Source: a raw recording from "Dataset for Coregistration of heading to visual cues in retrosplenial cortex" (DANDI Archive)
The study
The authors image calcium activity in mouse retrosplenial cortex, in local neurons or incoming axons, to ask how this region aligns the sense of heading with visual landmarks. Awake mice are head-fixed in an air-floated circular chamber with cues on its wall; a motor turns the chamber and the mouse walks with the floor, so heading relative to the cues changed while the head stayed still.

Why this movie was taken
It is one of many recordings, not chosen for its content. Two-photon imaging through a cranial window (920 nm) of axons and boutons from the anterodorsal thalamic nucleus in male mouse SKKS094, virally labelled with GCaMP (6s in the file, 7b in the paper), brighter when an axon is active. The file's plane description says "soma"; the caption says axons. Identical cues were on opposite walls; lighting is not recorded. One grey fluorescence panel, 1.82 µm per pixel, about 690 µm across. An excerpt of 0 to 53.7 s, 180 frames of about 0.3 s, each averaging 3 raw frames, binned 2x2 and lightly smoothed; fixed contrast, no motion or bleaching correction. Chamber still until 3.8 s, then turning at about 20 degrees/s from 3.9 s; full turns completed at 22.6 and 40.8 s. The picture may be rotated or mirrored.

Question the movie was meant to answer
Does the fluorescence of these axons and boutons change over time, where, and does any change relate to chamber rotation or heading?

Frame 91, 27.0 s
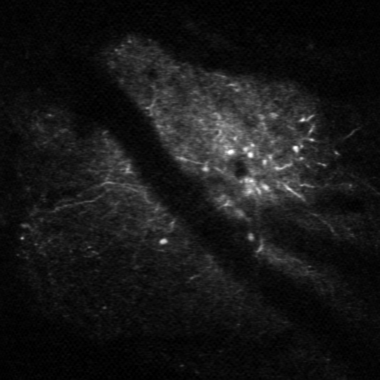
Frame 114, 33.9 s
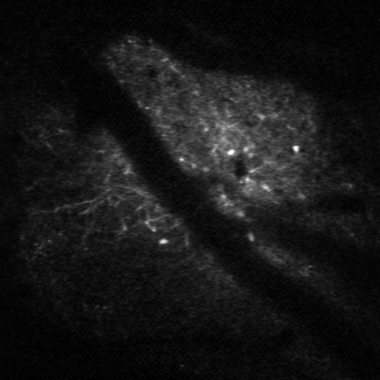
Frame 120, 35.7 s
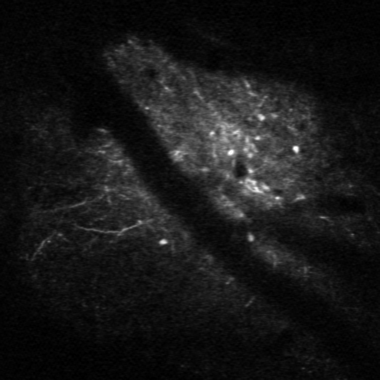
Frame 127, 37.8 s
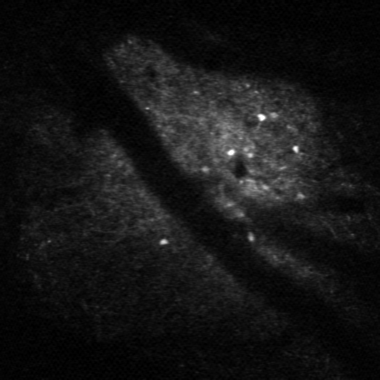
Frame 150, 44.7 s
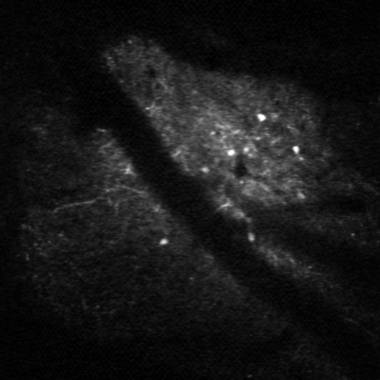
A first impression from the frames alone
Two axon groups keep a short order while their chamber headings change. Seen: the arching axon is up at 27.0-27.6 s and the tuft group at about 28.2-29.1 s. The arching axon is up at 32.4-33.6 s and the tuft group at about 35.1-35.7 s. The arching axon is up at about 43.5-44.7 s and the tuft group at about 45-46.2 s. The lag is roughly 1.5-2 s three times, although the headings differ widely. The order is not universal: the 12-14 s arching event has no prompt tuft event after it. Known: head-direction networks tend to keep relative tuning between cells even when the whole map slips. Inference: this could be a compass sequence preserved internally while its anchor to the chamber moves. The notes treat each group's heading separately and do not report this order.

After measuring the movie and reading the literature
Thalamic axon flashes: apparent fixed order not established
Two separate thalamic nerve fibres in a mouse's brain flash one after the other three times as its surroundings turn, but elsewhere in the same minute they fire alone or in the reverse order, so this clip does not show a fixed internal compass sequence.

The tests this claim needs came out against it or could not be run. Over the whole clip the proposed lag is not above circularly shifted data (p=0.39). The full recording, light state and an independent angle decoder were not available, and the soma movie failed as a positive control for heading tuning.

Thalamic head-direction axons should fire in an order set by their preferred directions. If the compass slips, two axons keep their angular separation, but order in time should reverse when the internal bump reverses. The first reader saw two groups fire in the same order three times at different headings and proposed a preserved sequence.

After motion correction, the arching axon with its vein-edge partner share one time course (r=0.93), and the tuft, oblique segment and spots another (r=0.83-0.95), with almost no correlation between groups. They are independent sources. Image shifts and a steady spot do not follow them.

Three successions are real: lags of 1.39, 2.85 and 1.60 s. They are 3 of 5 arch events. The same frames also contain the reverse: tuft at 44.74 s, then the strongest arch event at 46.42 s. The arch fires at 11.6 s without the tuft, and the tuft at 6.9 s and weakly at 22.6 s without the arch. An onset count at the preset lag gives p=0.035, but 0.76 once the lag window is free. Multi-ROI groups show no excess of ordered pairs (3 against 4.3); counting single-ROI groups does (p=0.01), perhaps from split axons. Ten onsets alternate perfectly, noticed afterwards; simulation shows this is rare for both ring and independent pairs. The lag test detects a simulated ring pair in 42-84% of runs, so its negative is moderate evidence.

Neither group repeats with heading over two turns. Few ROIs do in any of the six movies, so darkness, drift, weak anchoring and timing cannot be separated. A ring model is not clearly above shifted data here (p=0.07, 1.5 SD), although simulated drifting rings exceed theirs by more than 10 SD; three of four other axon movies were above shifts and one below.

Averaging to 0.3 s cannot create second-long lags; choosing a short window can create an apparent order.

The compass reading survives only as a bump moving back and forth, which predicts reversal, not fixed order. Coherent unanchored pairs are published for rat pups (PMC5835142), and drift or rigid offsets for mice (PMC10060160; PMC10932540). The source reports coherent remapping and dark drift but, in what I read, no axon order.

Verdict: events real, fixed order not established, mechanism untested.

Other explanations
1. Two head-direction axons at fixed angular separation on a bump that drifts and reverses relative to the chamber (about 20%). For: A-U-A fits a reversal; precedent in print; ring model beats shifts in 3 of 5 axon movies (other5, other2, other3). Against: the ring model is not clearly above shifts in this movie (-2520.5 against -2558 SD 25, p=0.07), while simulated drifting rings exceeded their shifts by about 12 to 33 SD in 8 of 8 runs. One of two simulated heading-locked runs also failed, so the test is imperfect, and other6 came out below its shifts.
2. Order in time fixed regardless of direction (<5%): contradicted by U 44.74 -> A 46.42 and A at 11.6 s without U.
3. Motion, focus or depth (<5%): A and U are independent and shifts do not follow them.
4. One axon cut in two (<2%): A-U r near zero.
5. Responses to the two identical cues: scattered headings argue against it, but visual modulation is untested.

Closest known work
Nearest: PMC5835142 (opened): infant rat ADN head-direction cells keep pairwise temporal and spatial coupling, and activation sequences for each turn direction, while unanchored. Same: the idea proposed here. Differs: pups, spikes, free movement. Left as new: nothing established; only an untested preparation (axon terminals, head fixed, chamber turning).
PMC10060160 (opened): mouse ADN calcium imaging with decoded offset drifting in dark and under cue manipulation; somata, freely moving.
PMC10932540 (opened): mouse ADN pair offsets rigid after cue rotation (r=0.91), correlated ADN-retrosplenial drift in dark; tetrodes.
PMC9770022 (opened): rats under continuous rotation lose directionality and drift; pairs generally coherent, marginally incoherent in dark rotation.
PMC10082791 (opened): source paper; coherent remapping of retrosplenial somata.

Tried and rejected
Cross-correlograms with all circular shifts. Onset order, alternation and motion controls. Turn-to-turn reliability in six movies: main 6% of 250 ROIs above 0.5 against null 4.5-11%; simulated units with no to mild drift 83-99%, strong drift 3-5%. The soma movie, meant as a positive control, FAILED: 3.7% above 0.5, mean r at the same heading -0.08 (its offset scan in a check returned nan), so missing heading tuning cannot be blamed on these axons. Ring-state model, repeated with 40 shifts and simulations. Ordered-pair counts in five axon movies. Not possible here: the full recording, light state, independent decoding of a latent angle.
Processing: averaging three raw frames (0.3 s), binning and smoothing cannot make lags of 1.4-2.9 s or reverse them; slow indicator decay blurs offsets, so half-rise times were used. Excerpting matters: 54 s holds only five main events per group and about 2.7 turns, and choosing frames 91-164 strengthens the order.

